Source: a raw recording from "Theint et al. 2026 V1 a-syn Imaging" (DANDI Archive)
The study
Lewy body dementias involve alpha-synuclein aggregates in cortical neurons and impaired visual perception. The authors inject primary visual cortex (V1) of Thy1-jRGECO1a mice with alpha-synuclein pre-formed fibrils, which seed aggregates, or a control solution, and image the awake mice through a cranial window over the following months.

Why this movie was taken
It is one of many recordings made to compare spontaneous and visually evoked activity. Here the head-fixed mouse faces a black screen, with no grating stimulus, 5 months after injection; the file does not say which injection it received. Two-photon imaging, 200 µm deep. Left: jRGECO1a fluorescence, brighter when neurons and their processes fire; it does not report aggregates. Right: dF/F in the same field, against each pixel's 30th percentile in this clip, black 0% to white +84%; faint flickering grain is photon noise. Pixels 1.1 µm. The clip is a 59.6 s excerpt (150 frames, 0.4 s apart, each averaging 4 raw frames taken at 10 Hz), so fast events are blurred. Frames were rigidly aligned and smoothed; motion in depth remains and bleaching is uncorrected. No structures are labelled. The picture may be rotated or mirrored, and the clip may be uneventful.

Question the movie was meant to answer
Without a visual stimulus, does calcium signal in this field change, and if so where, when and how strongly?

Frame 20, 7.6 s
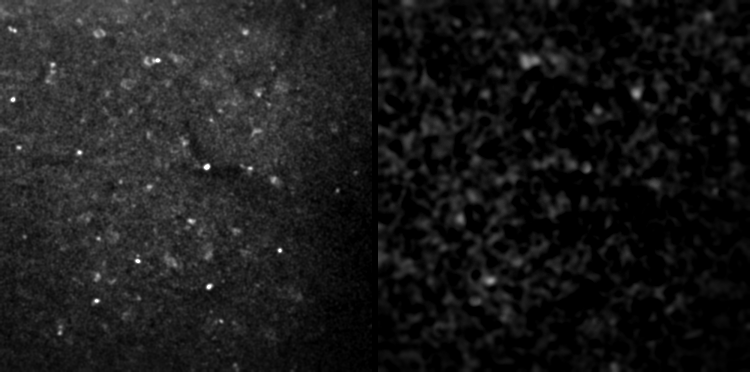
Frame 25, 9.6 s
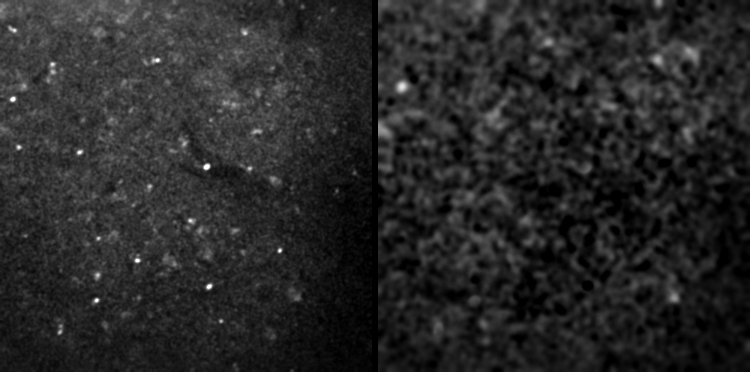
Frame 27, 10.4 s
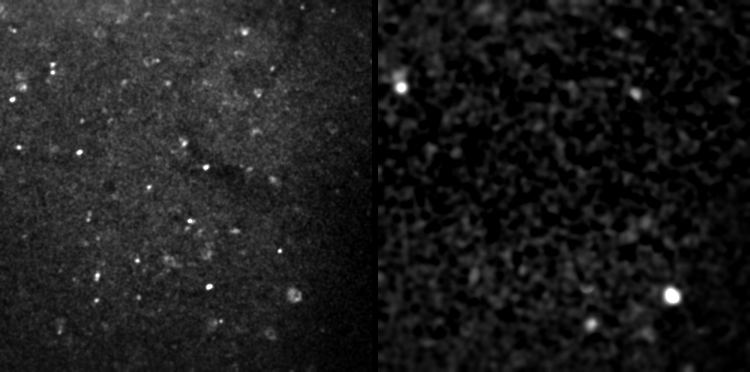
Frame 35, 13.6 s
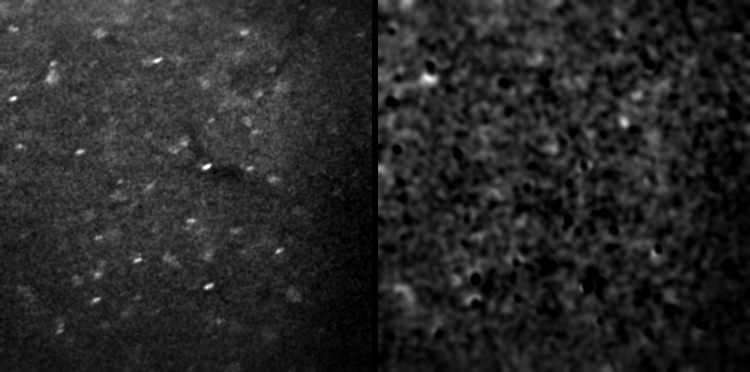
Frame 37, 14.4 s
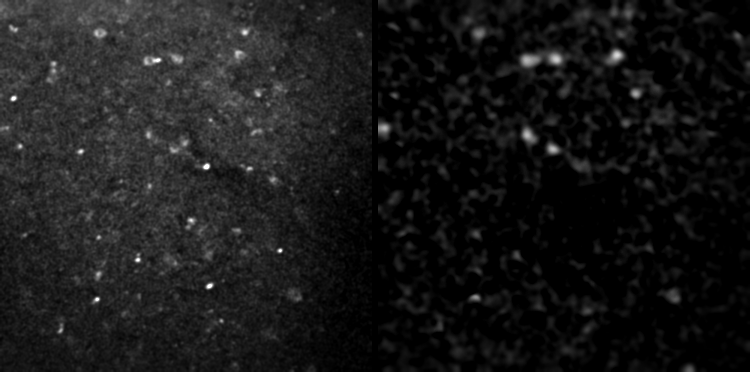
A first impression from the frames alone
A single neuron that the notes split into several is active in long episodes bracketing both brain movements, each apparently starting before the strong movement. The close-ups put a bright soma at the same place at 0.0, 7.6, 8.4, 10.0-15.2, 22.0, 44.8, 50.8, 52.4, 54.0-54.4 and 56.0 s. The notes call it by turns an upper-field ring-like cell, an opposite-side soma and a 'neuron farther across'. Its two longest episodes surround the movements at 12.8-14.0 and 51.2 s. It is already raised at 7.6-8.4 s, before the deposits dim at 8.8 s, and intense at 50.8 s, before the smear. At 22.0 s the deposits also lose slight sharpness. Inference: the cell may receive arousal-, motor- or whisk-related input that rises before the body moves. Against this, the compact spot beside the vessel shows a dF/F crescent at 7.6-9.6 s, so a small tissue shift may already have begun, and the 44.8 s event has no recorded movement. Two strong movement episodes are too few to establish a link.

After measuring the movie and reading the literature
One visual neuron active around two brain movements
One nerve cell in a mouse's visual cortex was most active around the two moments when the brain visibly moved, but five of its seven active episodes had no strong movement, so this minute of film cannot show that it anticipates movement.

The test that matters, neuron against measured behaviour at 10 Hz, could not be run, and what could be run is split. Five of this cell's seven active episodes contain no strong movement.

The first reader suspected that several notes described one neuron. That is right: in 13 of 13 event images a compact soma at row 93, column 258 brightens with the same centre and footprint. Its two longest, brightest episodes, 7.2-16.4 s and 50.4-54.4 s, each peak near +103%. Static deposits mark strong tissue movement at 11.6-14.4 s and at 51.2 s. So its main episodes surround both movements, 2 of 2.

Blur or focus is unlikely to explain this. Deposits lose brightness as the soma gains it, and the soma looks the same in still frames. The dip at 13.6-14.4 s may be blur.

The claim that activity comes first is weak. In bout 1 deposits already dim at 7.6 s, when the soma first passes 30%, so the reader's order there is wrong. In bout 2 the soma reaches +25% at 50.4 s and +70% at 50.8 s while deposits are still, and movement appears at 51.2 s. That is one bout of two, one or two averaged frames, and the lead vanishes at 3-4 SD thresholds. Each frame averages four raw frames, so blur is as large as the lead, and prior alignment may hide early shifts. The 1.2 s lead in the cross-correlation moves to zero when large movements are clipped.

Whether the cell is linked to movement at all is undecided. It ranks first of 44 clean cells. Corrected across those cells, the link has p=0.24 with movement unclipped and 0 of 66 shifts with it clipped; the joint two-bout test gives p=0.12 or 0.013, depending on where bout 1 is said to start. Outside the bouts r=0.21, p=0.08. A small tissue change does accompany the 22.0 s event. Five other movies, one bout each, gave no repeated pre-movement cell; the same-mouse movie at this depth shows other tissue.

Seen: one often active cell that is brightest around two tissue movements. Inferred: modulation by behavioural state, about even odds, with chance overlap close behind. Cause and mechanism are untested, and nothing here extends beyond this cell and minute. The nearest paper opened, PMC9512619, already describes prolonged visual cortex responses to spontaneous fidgets; PMC5030095 covers locomotion in darkness. What remains new is at most one unconfirmed early onset. The mouse's injection is unknown, and the source paper could not be opened.

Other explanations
(1) Chance overlap of an often active cell with two movements, about 40%. FOR: above 0.3 in about 30% of two-frame windows; 5 of 7 episodes without strong movement; chosen after the fact; corrected p 0.24 and 0.12 in two of four tests. AGAINST: its two longest, brightest episodes contain the two strong bouts; the other two corrected tests favour a link.
(2) Focus, displacement or processing artefact for the whole signal, about 4%. FOR: tissue change does begin at 7.6 s; the soma dip at 13.6-14.4 s coincides with the worst blur. AGAINST: same footprint in still frames; 0.70 at 50.8 s with still deposits; 0.77 at 42.8 s before slight deposit dimming at 43.2 s; deposits lose signal while the soma gains it.
(3) Input rising before body movement, about 6%. FOR: one 0.4 s lead (0.8 s by the 0.2 dF/F criterion) at 51.2 s; unclipped cross-correlation peaks with soma 1.2 s ahead (0.51). AGAINST: 1 of 2 bouts only, lost at 3-4 SD; clipping movement moves the peak to zero lag (0.61); brain displacement may follow whisking or limb movement.

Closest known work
Nearest: PMC9512619 (opened, passages). Two-photon imaging of mouse visual cortex around spontaneous fidgets: many cells show prolonged responses, some transient, some sustained, with motion artefact considered. Differs: aligned to labelled behavioural onset, with the preceding 3 s as baseline; no pre-movement rise in the passages read. Left as new here: at most one single-cell, one-bout lead, not established.
PMC5030095 (opened, passages): locomotion responses in V1; in darkness most VIP and PV cells responded and excitatory cells were largely unresponsive. Differs: running was measured, GCaMP6f, cell types known.
PMC8643497 (opened, passages): fibril-seeded mice, somatosensory cortex; more cells favour whisking-associated activity, counted from 1 s before whisking onset. Differs: area, striatal seeding, whisker video; this mouse's injection is unknown.
PMC5883328 (abstract only): arousal modulation of V1. PMC7318612 (abstract only): z-motion artefacts.

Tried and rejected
Residual rigid shift flips within about ±0.4 px and was uninformative, since frames were already aligned. A first script crashed on a library argument. In the unfiltered ROI set, (165,212) and (58,161) ranked above this cell at zero lag; the first lies beside the vessel-side static spot (edge artefact), the second by another static spot; both were excluded afterwards. Cells (295,294) and (334,270) are also raised at 51.2-52.6 s, and (295,294) at 11.6-13.4 s. A stricter local motion detector flagged 8 frames, all with soma at least 0.35, but outside the bouts only one (22.0 s), so its p=0.01 is one coincidence. By that detector 3 of 9 soma peaks above 0.5 lie within 0.4 s of movement inside the two bouts, 1 more at 22.0 s, 1 within 0.8 s (15.2 s) and 4 near none (10.4, 42.8, 46.0, 55.6 s).
PROCESSING: 4-frame averaging blurs each onset by up to 0.4 s, the same size as the lead in bout 2. Rigid alignment removed the original shifts, so early whole-field movement may be missed. A 60 s excerpt gives only two bouts. dF/F baseline choice does not create the timing: the left fluorescence panel shows it too.

